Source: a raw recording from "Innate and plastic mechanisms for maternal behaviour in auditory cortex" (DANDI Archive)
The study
Mouse pups away from the nest emit ultrasonic distress calls, and virgin females can learn to retrieve them while co-housed with a mother and litter. The authors image excitatory or inhibitory neurons while playing tones, pup calls and altered calls, to ask how much of the cortex's sensitivity to calls is innate and how experience and oxytocin shape it.

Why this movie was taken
It is one of many recordings made at successive stages of co-housing (naive baseline, first retrieval, 24 h later). Mouse NV28 (C57BL/6), tested for retrieval every 12 h, had just begun to retrieve. Prototypical calls (common interval between syllables; session label 61f, js1, j4a) were played; sound times are not stored. One grey panel shows two-photon imaging in vivo of a calcium indicator (type not recorded) in inhibitory neurons; brighter means more calcium. Raw frames 445-678 of 1220, at 3.90625 per second, give a 58.62 s excerpt. A running mean of 5 frames (1.3 s) and slight spatial smoothing blur brief events. Contrast is fixed; motion and bleaching are uncorrected. Fine flicker is photon noise. Scale is not recorded; the picture may be rotated or mirrored. The excerpt was not chosen for its content and may be uneventful.

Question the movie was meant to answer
Do inhibitory neurons in auditory cortex change their calcium signal while prototypical pup calls are played at this stage, and if so, which cells and how?

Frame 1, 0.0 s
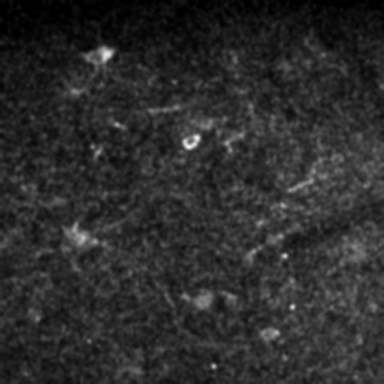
Inhibitory interneurons, a minority of cortical neurons, carry the calcium indicator here, so the labelled cells sit sparsely among unlabelled, mostly excitatory neighbours. When an interneuron fires, voltage-gated channels admit calcium and the indicator brightens within a fraction of a second, then fades as pumps and buffers clear the ion. Its GABA release limits and times excitatory firing. In other work, pup experience and oxytocin shift the balance of excitation and inhibition for calls; this recording asks which interneurons respond to prototypical calls just as this virgin begins retrieving.

At this moment, a handful of somata stand out above dim neuropil. Two have an angular, multipolar outline with dendrites leaving the body, and a few rounder ones are fainter. Short bright segments are probably dendrites crossing the optical plane. One small, intense ring suggests indicator kept out of the nucleus, though its size and brightness could also mean an unusually loaded or unhealthy cell. The dark oblique band is probably a blood vessel or its shadow.

One frame cannot separate activity from indicator level or depth, so brightness here is only a baseline. No cell can yet be called active, and call times are unknown; rises against this baseline will be informative.

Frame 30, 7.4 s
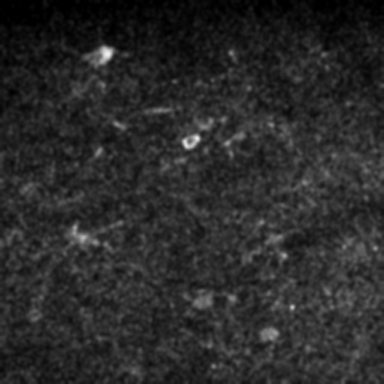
No interneuron soma shows an abrupt calcium rise over these seven seconds. The upper multipolar cell stays bright and drifts up by about a fifth, too slowly for a burst. Its counterpart on the left dims by roughly a quarter over the first three seconds, stays low until about 5 s and then only partly recovers; falling calcium or a slight focus shift could do this. The ring-shaped cell fluctuates without a trend, so its brightness is more likely to reflect indicator load than a burst of firing, though a steady firing rate could look the same.

The fine processes change more. A dendrite-like segment beside the presumed vessel fades, partly returns twice and is faint at the end, and a thin curved process below that vessel shows at 4.9–6.1 s, then is lost. Local calcium entry could do this; so could brain movement carrying thin neurites through the optical plane, to which they are more sensitive than somata (PMC7318612). Nothing here can be assigned to a call; if calls played, they evoked no large response in these somata.

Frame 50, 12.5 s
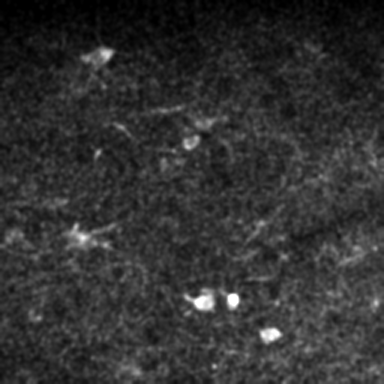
Four interneurons now show a strong rise in somatic calcium, the first convincing activity here. The lowest cell and the left multipolar cell lead: the lowest climbs from about 9.5 s and the left cell brightens by half between about 10 and 11.5 s, then eases slightly. The neighbouring pair below follows, rising gradually from about 10 s and then jumping at 12.0–12.5 s, when the small member nearly doubles and a stub of dendrite brightens beside its larger neighbour. Such rises probably reflect bursts of spikes opening voltage-gated calcium channels.

The focal plane also shifts: by 11.8 s the ring-shaped cell fades by about a quarter, and a bright punctum is nearly lost by 12.5 s. Motion may therefore alter these signals, but somata are large enough to change relatively little when displaced by a few micrometres (PMC7318612), and these ones roughly double or more while the neuropil stays at baseline.

Shared input could recruit all four: a call, or arousal and movement, which change some interneurons' activity in other work. Without sound times, these cannot be separated.

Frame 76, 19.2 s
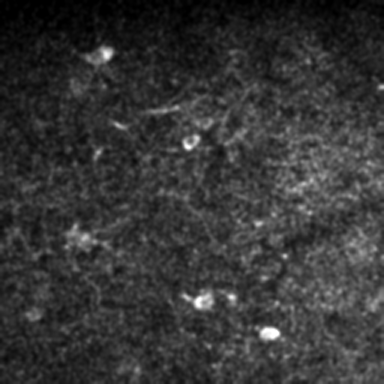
The three interneurons that rose together now separate, so they share some input but not all of it. Calcium in the neighbouring pair peaks around 13–14 s, the larger member holding near its peak to about 14.6 s, then falls over several seconds. The small member fades to a faint remnant and the larger one dims until a darker centre shows again, as expected when firing drops and pumps clear calcium more slowly than it entered. The left multipolar cell has a second, larger peak at 13.6–14.6 s and fades too.

The lowest cell declines until about 16–17 s, then brightens again by 18.2 s and regains its earlier peak by 19.2 s while the pair stays flat. Its rise to about one and a half times its trough, with its neighbours unchanged, suggests a second burst of its own.

At 19.2 s, neuropil on both sides of the presumed vessel begins to brighten and new thin processes appear near the ring cell. Broad brightening of neuropil points to calcium entering many interneuron neurites at once, although tissue movement is not excluded; neither can be tied to a call.

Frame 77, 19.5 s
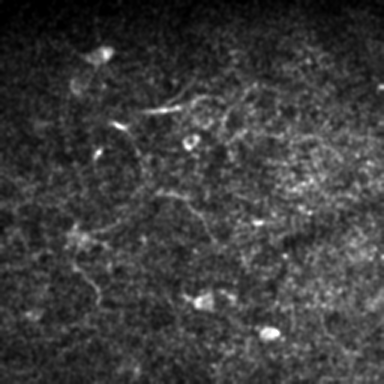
Calcium is now entering the neurites of many interneurons at once. In about a quarter of a second, the straight segments above and left of the ring cell brighten sharply, a curved process beside them emerges, and the long process below the ring cell becomes continuous, while the neuropil around the presumed vessel rises with them. The straight segments were already visible and sharp, and they gain signal in place without becoming narrower, as they would if they were being focused. The left multipolar cell's dendrites also stand out.

The known somata do not join in: the ring cell changes little, the larger member of the lower pair dims slightly, and the lowest cell stays bright from its own earlier burst. The neurites therefore probably belong largely to interneurons whose bodies lie outside the plane, or carry synaptic and dendritic calcium that does not reach these somata. A small focus shift may add to the change, since the larger lower soma alters its outline. A call, arousal or spontaneous network activity could drive such a wave; none can be chosen here.

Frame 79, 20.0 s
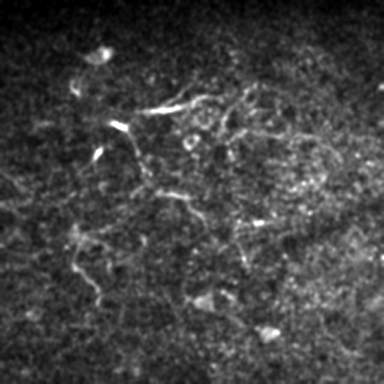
The wave of calcium in interneuron neurites reaches its height. Over half a second, the segments above and left of the ring cell climb to nearly three times their level before the wave, the curved process becomes a beaded, continuous neurite, a branch appears beside the bright punctum near the presumed vessel, and a dendrite below the left multipolar cell lights along its length. Neuropil rises with them, by about half to three-quarters on the vessel's side of the field and less toward the left multipolar cell. Neuropil is a fine, near-uniform mesh, so a small change of depth should hardly alter its average; synchronous calcium entry explains this better.

The somata do not follow. The lowest cell and the larger member of the lower pair dim, and the left multipolar soma is overtaken by its own dendrites. Inhibition of these cells by the active ones is one possibility, but their outlines also become more angular, so a modest depth shift probably accompanies the wave. No call response can be read here without sound times.

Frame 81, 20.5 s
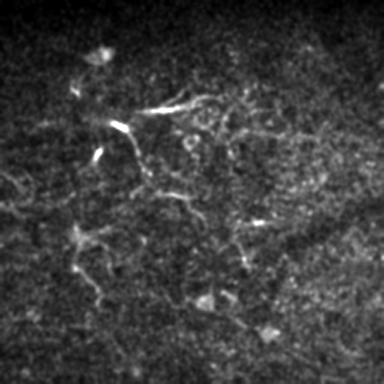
The interneuron neurites are starting to clear their calcium, the finest ones first. Over this half second, neuropil above the presumed vessel drops by nearly a fifth and the row of puncta there fades in place, while the thick segments above and left of the ring cell hold close to their peak. Thin processes have more membrane for their volume than thick dendrites, so pumps can empty them faster; the difference could also mean that the thick dendrites kept receiving input. Their brightest parts are near the display's limit, which may hide a small decline.

The lowest of the three earlier co-active somata dims by about a fifth, as it would if calcium were being cleared after its own second rise. Its outline is also more angular, so a slightly different slice through the body may contribute. No soma starts a new rise, so the wave remains mainly an event of neurites, and no call response can be assigned.

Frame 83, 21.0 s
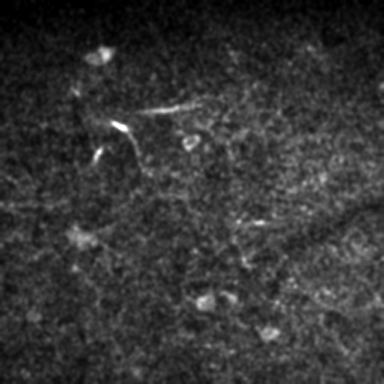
Calcium is now falling through most of the active interneuron neurites. Between 20.5 and 21.0 s the straight segment above the ring cell and the process below it lose over a third of their signal, and the side branch and the left multipolar cell's dendrites fade with them. The short segment left of the ring cell falls only by about an eighth and keeps its descending branch. Neuropil continues down, though it stays above its earlier baseline. Every neurite dims where it lies, at a different rate, as expected when dendrites of different calibre or different cells clear calcium after a shared rise.

The left multipolar soma looks fuller as its bright dendrites recede, and the lowest cell dims further with a darker centre, probably its indicator-poor nucleus. Falling calcium and a small change of depth could both produce these outlines, so they are not evidence of new firing. No interneuron shows a separable call response.

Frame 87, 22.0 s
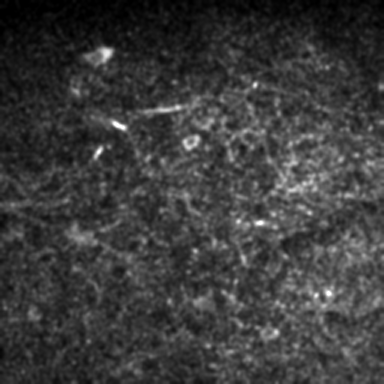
A second wave of calcium begins in the interneuron neuropil while the lower somata lose their signal. Neuropil above the presumed vessel stops falling at about 21 s and climbs by roughly a third by 22.0 s, with fine neurites and puncta brightening on both sides of the vessel. The bright segments left of and above the ring cell hold at about twice their quiet level, so their calcium never returned to rest.

The larger member of the lower pair dims sharply between about 21.0 and 21.5 s and is a faint patch by 22.0 s; the cell below becomes a dim ring around a dark centre. That drop is much quicker than the pair's decline after its 13.6 s peak, and the ring outline is new, so a depth shift probably removes part of the somatic signal. Suppression by the newly active interneurons would also fit and cannot be excluded. The ring cell barely changes. Without sound times, this second wave cannot be called a call response.

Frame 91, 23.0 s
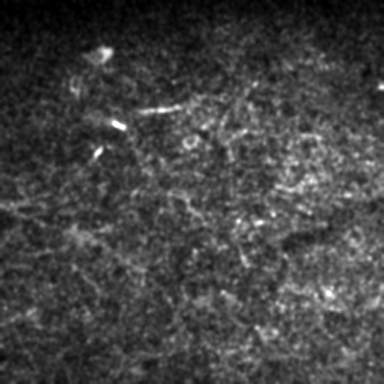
The second wave of neurite calcium peaks. By 23.0 s the neuropil around the presumed vessel is about three-quarters above its quiet level, slightly more than in the first wave, and the segments left of and above the ring cell rise again together with the central neurite. An oblique process links the bright punctum right of the ring cell to a branch below it, and a process reaching away from the left multipolar cell becomes traceable. The thick dendrites peak lower than in the first wave and the neuropil higher, so the two waves probably recruit overlapping but not identical sets of interneurons.

The lower pair stays faint, so these somata do not share the wave. Faint ring-shaped profiles beneath the upper multipolar cell and below the vessel are possibly somata cut through indicator-poor nuclei; the lowest cell also keeps a dark centre, so the plane is probably still slightly displaced. That displacement would not raise neuropil and many separate dendrites together. No call response can be assigned.

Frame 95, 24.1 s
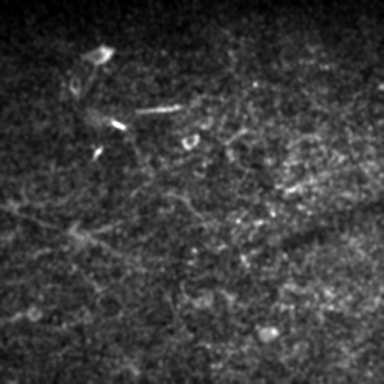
The interneuron neurites begin to clear the second wave of calcium. Neuropil flanking the presumed vessel dims by about a sixth over this second, the segments left of and above the ring cell fall with it, and the curved neurite above the vessel gives way to a straighter process. The left multipolar cell's radiating dendrites remain traceable, so some of its arbour is still loaded with calcium.

The lowest of the earlier co-active cells moves the other way: its dim ring fills by 23.3 s and becomes a bright, smooth oval by 24.1 s, about a fifth brighter, while the neighbouring pair does not recover. Firing is possible, but its dark centre closes as it brightens, and the upper multipolar soma and a small ring-shaped soma at lower left change outline too. A shift in depth probably contributes to these somatic changes, even though the fall in the neurites looks like calcium clearance. No call response can be assigned.

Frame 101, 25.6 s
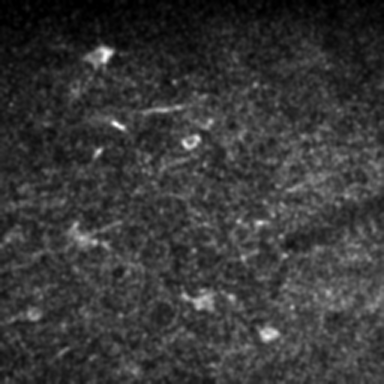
The interneuron neurites continue to empty of calcium after the second wave, while some lower somata regain signal. Neuropil above the presumed vessel falls by about a fifth, and the straight process there holds until about 24.8 s, then fades in place by 25.6 s while two nearby puncta persist. The short segment left of the ring cell falls until about 24.6 s and then holds at nearly twice its quiet level, so different neurites clear at different rates; the decline lasts several seconds, as for calcium leaving after strong activity.

The larger member of the lower pair fills in gradually and regains stubby processes, and the cell below it stays bright, turning from a smooth oval to an angular body. The small member of the pair does not follow. Renewed firing could account for these rises, but a gradual return of the plane toward their bodies is as likely, because the outlines change. Round dark gaps in the lower field are probably unlabelled cell bodies or small vessels. No call response can be assigned.

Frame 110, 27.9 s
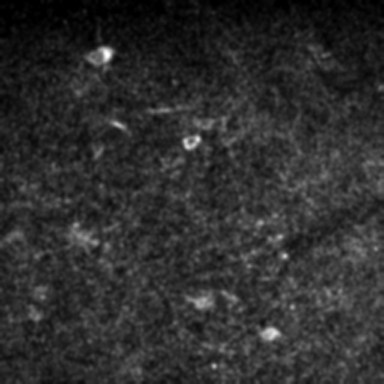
The interneuron neurites beside the presumed vessel make a third, smaller rise and then return toward rest. Neuropil there lifts by about a quarter between 26.1 and 27.1 s and falls again by 27.9 s. The oblique process above the vessel follows the same course, faint at 26.1 s, a beaded line by 27.1 s and almost lost at 27.9 s; it reappears in the same place as before, as one neurite loading and clearing calcium would. The segment left of the ring cell meanwhile keeps declining from the earlier waves. A punctum at the vessel's near end brightens as those above it fade, so movement or a separate input acts there.

The somata mostly dim: the larger member of the lower pair falls after its 26 s maximum, faster after 27.1 s, and the left multipolar body blurs. The cell below stays bright but rounder. The ring cell closes from a U into a ring, which suggests some change of depth. No soma shows a fresh rise, so no call response can be assigned.

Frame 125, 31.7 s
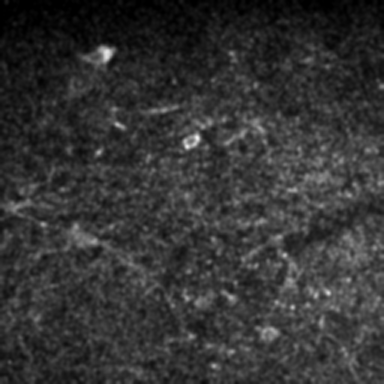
The three lower interneurons brighten together by 28.7–29.2 s, then fade, giving a second candidate for shared firing. The lowest cell gains over a third while staying a smooth oval, and its rise and later dimming could reflect spike-driven calcium entry and clearance; the pair's rise is smaller. The upper multipolar and ring cells do not brighten with them. However, the small member of the pair changes from elongated to compact and back, so movement probably contributes.

The later fall is harder to read as clearance. By 30.5 s the lowest cell has become angular after losing almost half its signal in about a second, and by 31.7 s it is a dim ring, which favours a new depth. Meanwhile neuropil near the vessel starts a slow rise, and the left multipolar cell's long dendrites, a branched neurite at the field's left edge and a faint triangular profile below the vessel emerge, so some neurite calcium entry is also likely. Puncta gather below the vessel from 29.7 s, possibly axonal varicosities.

This repetition keeps coordinated activity plausible, but without sound times it cannot be called a call response.

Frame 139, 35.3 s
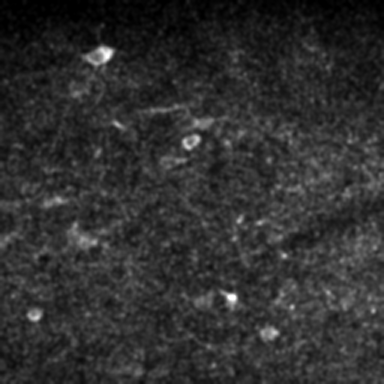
Two small interneurons now brighten together, the first event to involve the ring-shaped soma at lower left. The small member of the lower pair sits near background until about 34.3 s, then roughly doubles to become the brightest of the lower somata at 35.3 s, with a short process attached. The lower-left soma gains more than half over the same second. The larger neighbour stays faint and the lowest cell gains only modestly, so this is not the shared rise seen earlier. Spike-driven calcium entry would fit that speed and selectivity, and the distance between the two cells points to common input.

Some movement is possible, since the upper multipolar cell's dark centre reopens and faint profiles appear on either side of the ring cell.

The neuropil has its own course. With the process above the presumed vessel it rises by about a third between 30 s and 34 s, then falls sharply as the two somata light up, probably because calcium clears from the neurites. No call response can be assigned.

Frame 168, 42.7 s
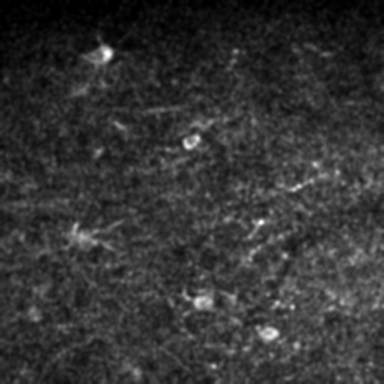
The three lower interneurons now give the strongest case yet for shared firing. The small member of the pair and the lower-left soma peak near 35.8 s, then ease. By 37.9 s all three lower cells are intense, the larger and lowest roughly doubling within a second; a stout dendrite lights up on the larger cell, as spike-driven calcium entry would produce, and the lower-left soma has a smaller second peak. The ring cell, neuropil and vessel's dark band change little over that step, and the upper multipolar soma dims. The left multipolar cell's dendrites become clearer, so it may have joined.

The fall is uneven. The lowest cell dims smoothly by about a third over some three and a half seconds, which fits calcium clearance. Both members of the pair drop abruptly near 39 s; the small one stays low, while the larger recovers by 40.7 s and falls again, so further firing or movement is mixed in.

By 42.7 s the neuropil rises by about half and neurites sharpen above and beside the vessel, probably another neurite calcium wave. Shared input, from a call or arousal, could drive either event, but neither can be assigned.

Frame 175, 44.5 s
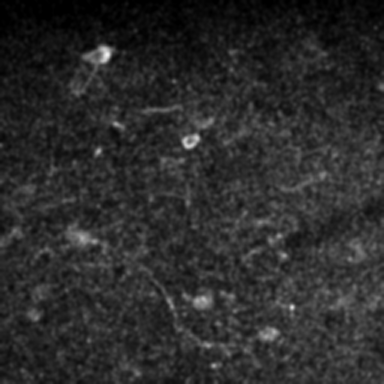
The neurite calcium wave peaks and subsides, and this time one lower soma rises with it. Neuropil near the presumed vessel is highest at about 43.3 s and falls by roughly a quarter by 44.5 s; the sharp neurites flanking the vessel fade with it, in place, as calcium clearance predicts. The larger member of the lower pair brightens by more than a quarter to 43.3–43.5 s with its stout dendrite visible, so spike-driven entry is likely, while its small neighbour stays faint and the lowest cell gains nothing.

The decline after 43.8 s is shared by the larger cell, the lowest cell and the left multipolar cell with its dendrites. It is faster for the larger cell than after 13.6 s, so some change of depth probably joins clearance. A long, curved neurite also appears between the left multipolar cell and the lower pair as the others fade, either because it comes into focus or because its own cell fires later. The ring cell stays bright, and no soma shows a separable call response.

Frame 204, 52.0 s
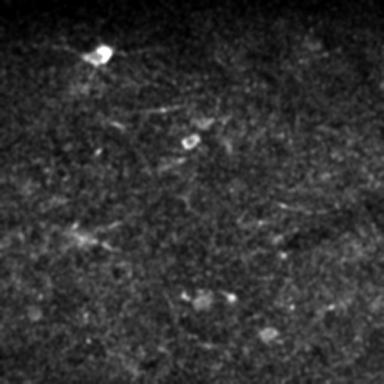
The upper multipolar interneuron becomes the most active-looking cell. Its soma rises by about a third between 48 and 49.4 s and stays high to 52.0 s, while lateral and descending dendrites and the neuropil beneath it brighten. Spike-driven calcium entry in soma and dendrites would explain this; the dendrites in view change, so a slightly different slice may contribute. The ring cell, usually steady, brightens by about a third to 50.4 s and then eases, its first clear upward excursion, though a small change of focus could also do this. Neuropil beside the presumed vessel changes only slightly, so this is not another wave there.

The lower cells behave separately. The small member of the pair and the lowest cell brighten briefly near 47 s and dim by 49 s; the lowest brightens again at 50.9 s, the small one hardly at all, and the larger stays faint. The long, curved neurite is brightest at about 49.4 s and nearly gone at 50.9 s, so movement between planes or alternate firing could link it to the lowest cell. No call response can be assigned.

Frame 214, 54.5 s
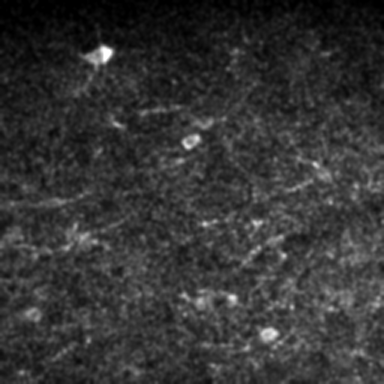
The lowest and small lower interneurons brighten together, another possible burst. The lowest cell rises by more than half between 52.5 and 53.5 s and stays bright, while its small neighbour recovers from a slight dip and peaks around 54.0 s. Their larger neighbour gains only a little and stays faint, so this is not the three-cell rise seen at 37.9 s. Neuropil is flat while the lowest cell rises, so spike-driven calcium entry is the simpler reading, although the curved neurite above the presumed vessel fades over the same step and some movement is possible.

A neurite calcium wave then starts. From 53.8 s neuropil near the vessel rises by about a third, and neurites emerge at the field's left edge, beside the vessel's near end and then above it, where the same beaded process was seen at 42.7 s. The upper multipolar soma has dimmed by about a fifth since 52.5 s, as calcium clears or as its slice changes; it trades lateral dendrites for a descending one, which favours some shift. No call response can be assigned.

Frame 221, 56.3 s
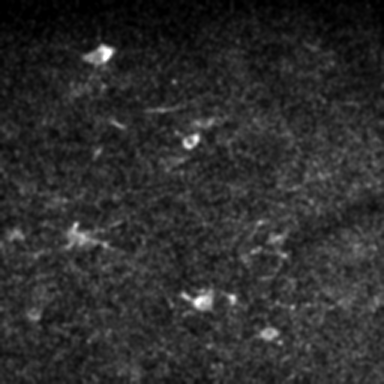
The larger member of the lower pair brightens steeply as a neurite calcium wave passes its peak. Its soma gains more than half between about 54.5 and 55.6 s, a stout dendrite stands out, and both stay bright to 56.3 s, as spike-driven calcium entry would produce. The same cell also rose during the wave at 43.3 s, so it may share that input. The left multipolar soma and the ring cell gain smaller amounts. The small neighbour peaks near 55.0–55.3 s and then fades, while the lowest cell dims and its darker centre opens, so the three lower cells are not rising together.

Neuropil near the presumed vessel peaks at about 55.0 s and is falling close to its quiet level by 56.3 s; the neurites above the vessel and at the field's left edge fade with it. A shared rise and fall of this kind fits calcium entering and leaving many fine neurites. The lowest cell's new outline suggests some change of depth as well, so the larger cell's firing is likely but not certain. No call response can be assigned.

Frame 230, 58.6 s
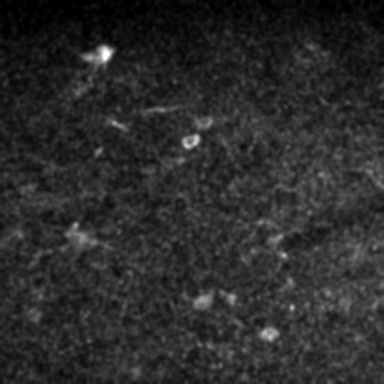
The larger member of the lower pair loses its signal, probably by calcium clearance with some change of depth mixed in. Its soma declines steadily from about 56.3 s, faster over the last second, and has lost about two-fifths of its signal by 58.6 s. Its small neighbour falls early and stays low. The lowest cell does the opposite, filling in and brightening slightly by 58.1 s; firing is possible, but a new slice would look similar. The left multipolar soma blurs and dims, and the ring cell returns to its usual level. Neuropil is quiet throughout, so no new wave is under way.

Over the whole excerpt, two kinds of calcium activity stand out: rises in the lower somata, of which that at 37.9 s is the clearest shared one, and waves in interneuron neurites, strongest near 20 and 23 s. They are largely independent in time. Small depth shifts alter some outlines, and without sound times neither a call response nor its absence can be established.

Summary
Inhibitory interneurons restrain and time the firing of excitatory neighbours by releasing GABA. Their spikes admit calcium through voltage-gated channels, and pumps and buffers then clear it. Here a few labelled somata lie among neurites and unlabelled cells, and two kinds of calcium activity appear.

Somata: three lower interneurons brightened together near 12.5–13.6 s (with the left multipolar cell), 28.7–29.2 s and 37.9 s. The pair declined over several seconds after its first peak, the lowest cell over more than three seconds after 37.9 s. At other times they separated: the small cell rose with the lower-left soma at 35.3 s, the lowest cell alone near 19 s, and the larger one near 43.3 and 55.5 s. The upper multipolar cell rose by about a third at 49.4 s.

Neurites: from about 19.2 s many dendrites and the surrounding neuropil brightened together, peaking near 20.0 and 23.0 s. Dendritic segments rose to between two and three times their quiet level and neuropil near the presumed vessel by half to three-quarters, then cleared over several seconds. Smaller waves peaked near 34, 43.3 and 55.0 s. Small depth shifts also occurred, changing some somatic outlines, most clearly at 22–23 s.

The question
The movie answers this only in part. Some inhibitory neurons do change their calcium: the three lower cells brighten together by 37.9 s while the ring cell, neuropil and vessel band change little, and the earlier rise near 13 s is also large. The neurite waves at 20.0 and 23.0 s are better explained by calcium than by movement: the segments were already in focus, brightened in place without narrowing, and rose with uniform neuropil, whereas the largest in-plane displacement (about 12–15 s) brought no such rise. In another recording of the same field in this mouse, during pitch-shifted calls, the same dendrites and neuropil also flash together. The waves and the lower somata are almost uncorrelated, so they probably report different interneurons or inputs.

Whether calls caused any of this is not answered. Without sound times, a call response, spontaneous firing and arousal look alike, and small or brief responses could be missed. One excerpt also cannot show an effect of retrieval experience.

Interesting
1. The neurite waves leave most labelled somata behind, and the lower somata dim as the strongest waves run. The active neurites may belong to interneurons outside the plane that inhibit these cells; a small depth shift could also dim them. Confidence is moderate for the waves and low for the inhibition. Volumetric imaging with a calcium-independent marker would separate the two.

2. The three lower interneurons sometimes rise together and sometimes apart. They may share an input, or electrical coupling if they are one subtype, alongside private inputs. Confidence is moderate. Subtype staining and paired recording would test this.

3. The small ring-shaped cell stays bright with an apparently indicator-poor centre. It fell by about a quarter near 12–15 s and rose by about a third near 50 and 55 s, so it is not silent for certain; focus could explain part of this. Targeted recording would show whether it fires. Arousal is a further candidate driver: in auditory cortex its transitions change overall activity only subtly (PMC10216262), so pupil, movement and call times are needed.

